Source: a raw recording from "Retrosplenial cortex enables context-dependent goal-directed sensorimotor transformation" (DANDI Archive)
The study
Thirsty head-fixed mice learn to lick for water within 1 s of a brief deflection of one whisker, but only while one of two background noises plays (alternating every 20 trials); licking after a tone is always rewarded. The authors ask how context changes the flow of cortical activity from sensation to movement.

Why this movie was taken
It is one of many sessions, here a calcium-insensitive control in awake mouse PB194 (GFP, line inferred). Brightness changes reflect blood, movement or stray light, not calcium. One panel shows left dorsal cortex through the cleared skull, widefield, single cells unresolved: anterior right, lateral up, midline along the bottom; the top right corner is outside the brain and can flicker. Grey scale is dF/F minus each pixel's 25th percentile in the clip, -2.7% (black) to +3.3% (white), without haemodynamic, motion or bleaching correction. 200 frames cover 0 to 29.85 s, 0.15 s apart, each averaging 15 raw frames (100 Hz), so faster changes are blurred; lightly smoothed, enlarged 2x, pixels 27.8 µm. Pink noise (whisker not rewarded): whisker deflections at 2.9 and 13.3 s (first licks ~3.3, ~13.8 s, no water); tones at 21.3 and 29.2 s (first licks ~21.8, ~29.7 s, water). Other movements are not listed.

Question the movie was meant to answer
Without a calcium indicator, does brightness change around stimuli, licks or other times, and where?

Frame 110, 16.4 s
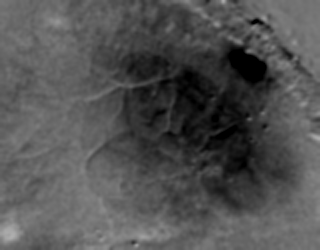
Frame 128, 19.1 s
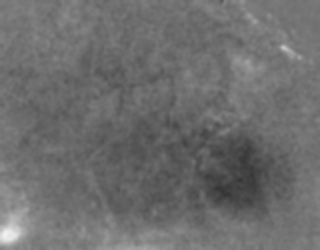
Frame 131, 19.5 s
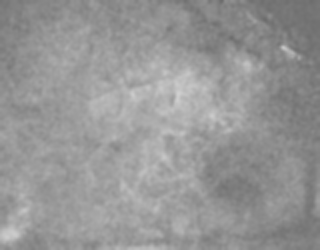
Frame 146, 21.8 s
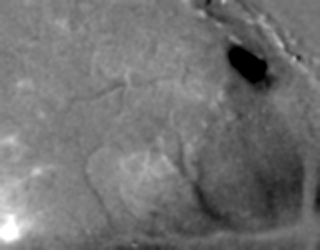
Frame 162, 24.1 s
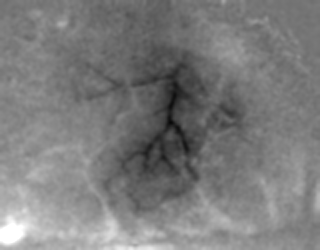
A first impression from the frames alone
Medial veins empty while arteries and tissue fill, in two separate episodes. Seen: by 17.0 s the arterial tree is black while the midline veins and posterior midline spot are bright. At 17.9 to 18.8 s, when few paired edges remain, a thin anterior vein segment and small islands near it stay pale inside almost black tissue. At 23.1 to 24.6 s the posteromedial veins shine as the arteries go black. Established: haemoglobin absorbs GFP light, and in running mice large draining veins lose haemoglobin before arteries fill (PMC11931294). Inference: movement or arousal shifts blood from the venous to the arterial side under a closed skull, leaving a two-signed pattern that one global regressor cannot remove. One episode follows a rewarded lick and the other no listed event, so reward is not required.

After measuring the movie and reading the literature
Midline veins brighten before arteries darken during movement
In mice whose brain glow does not report nerve activity, large veins near the midline usually brighten as the brain shifts with movement and arteries usually darken a little later, as expected if veins briefly lose blood, but movement itself may cause part of the vein brightening.

What could not be tested comes first: without raw images I could not register the movie, and movement is the main confound. A probable arterial branch brightens in displaced frames in 7 of 7 bouts, and in the other GFP movies strong vein brightening is rare in still frames (3/184, 14/194, 4/181). Shift or blur must contribute.

The mouse carries a fluorescent protein blind to calcium, so brightness mostly reports light lost to blood, plus movement. The first reader saw pale midline veins beside black arteries in two episodes and inferred a shift of blood from veins to arteries.

The paired picture is real. In still frames, medial veins stand at +0.31% and +0.29% against their flanks while arteries stand at -0.21% and -0.50%, in 2 of 2 episodes. Opposite signs at the same moment are hard to get from blur alone, though tilt or defocus of the medial cortex is not excluded.

The story built on it needs narrowing. Veins rise during or just after all seven displacement bouts, not two, but most of those peaks lie in moving frames. Across still frames, the vein change from before to after a bout is positive in 5 of 6, above +0.2 in 2 of 6, and -0.20 in one. Veins lead in the first large episode; in the second, arteries darken first, and veins are dark for about 1.5 s after the rewarded lick. A simple venous-to-arterial swap is therefore not shown. The pale islands are patches of smaller same-signed signal, the thin line is a lasting offset with motion edges, and the posterior spot saturates.

Three of three other GFP movies repeat vein brightening and arterial darkening, with veins first in 6 of 6 complete events; with the main movie, 7 of 8. Part of that lead may be displacement. GCaMP movies cannot test it.

Averaging 15 raw frames blurs fast motion and can add to vessel brightening; the percentile baseline can set an apparent sign but not the changes between frames; clipping flattens the arteries near 17.5 s.

I put movement-linked venous blood loss followed by hyperaemia at about 60%. Haemoglobin loss, vein diameter and pressure are untested. The searched passages of the source paper use GFP only as a sensory-response control. The nearest paper, PMC11931294, already reports an early draining-vein haemoglobin fall at running onset before arterial filling. What remains is a modest extension to licks and unlisted movements, and a caution for imaging near retrosplenial cortex. Whether one global regressor fails was not tested.

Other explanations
1. Motion, tilt or defocus as main cause of the vein brightening (about 30%). For: brightening concentrates in moving frames and A4 brightens too in 7 of 7 bouts. Against: +0.29 to +0.31 in still frames with arteries of opposite sign, 2 of 2 episodes. It could explain the early vein lead while later arterial filling is real. Registration needed; not possible here.
2. Reciprocal venous-to-arterial shift in a closed skull, as first proposed (about 5%). For: vein-artery correlation -0.53 in still frames. Against: arteries first in the second episode. My earlier argument, vein events without arterial filling at 6.3, 9.9 and 14.1 s, is weak: those peaks lie in displaced frames. Neither total blood volume nor pressure was measured.
3. Oxygenation or flow rather than volume (about 5%). Needs a second wavelength; not available.
4. Percentile baseline: shifts each pixel's zero and can change the apparent sign relative to zero, but cannot create changes between frames.
5. Reward as a requirement: movement without listed reward also brightens veins, so it is not required.

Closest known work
NEAREST, opened: PMC11931294. Locomotion causes an early total-haemoglobin fall in draining veins of the sagittal sinus, before the arterial rise, in awake mice. SAME: vessel class, sign, usual order, widefield optics. DIFFERS: running, two-dimensional spectroscopy through thinned skull and many animals, against licking/unlisted movement and single-wavelength GFP. It suggests pressure compression but measured neither pressure nor diameter. Its discussion cites Gao and Drew (dural constriction, pressure) and Zhang (kilohertz two-photon vein constrictions); those were not opened. LEFT AS NEW: only that a similar pattern appears around licks and unlisted movements in GFP controls of a licking task.
PMC6893036 (opened, passages only): regional blood-volume rises with locomotion, no change or slight opposite change in frontal cortex. PMC11931294 notes a similar draining vein in its Figure 2f; not seen.
PMC12119086 (opened, passages only): GFP rises about 1% at locomotion onset in V1 by two-photon; no vein-artery order found in the passages.
PMC4181491 (search abstract only): most dural vessels constrict during locomotion.

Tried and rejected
- SVD separates midline/vein signals from lateral arteries but mixes motion; not used as proof.
- Lag correlation, veins against arteries: broad minimum at 0 to +0.3 s (r=-0.39), no clear lead.
- First island segmentation found no pixels and stopped; fixed boxes used. First thin-line box missed it (gain above 1) and was replaced by a traced line.
- First artery trace in rec_16214412 missed visibly dark vessels. Retraced, it drops by 0.73-1.15, though its centring sat at the edge of the search range, so timing is approximate.
- GCaMP movies: calcium dominates.
- Edge-threshold onsets in rec_16214221 come late, with veins already bright; order there rests on half-rise times.
- 'Vein emptying without arterial filling' as proof against a swap: withdrawn, since the peaks lie in displaced frames where A4 brightens too.

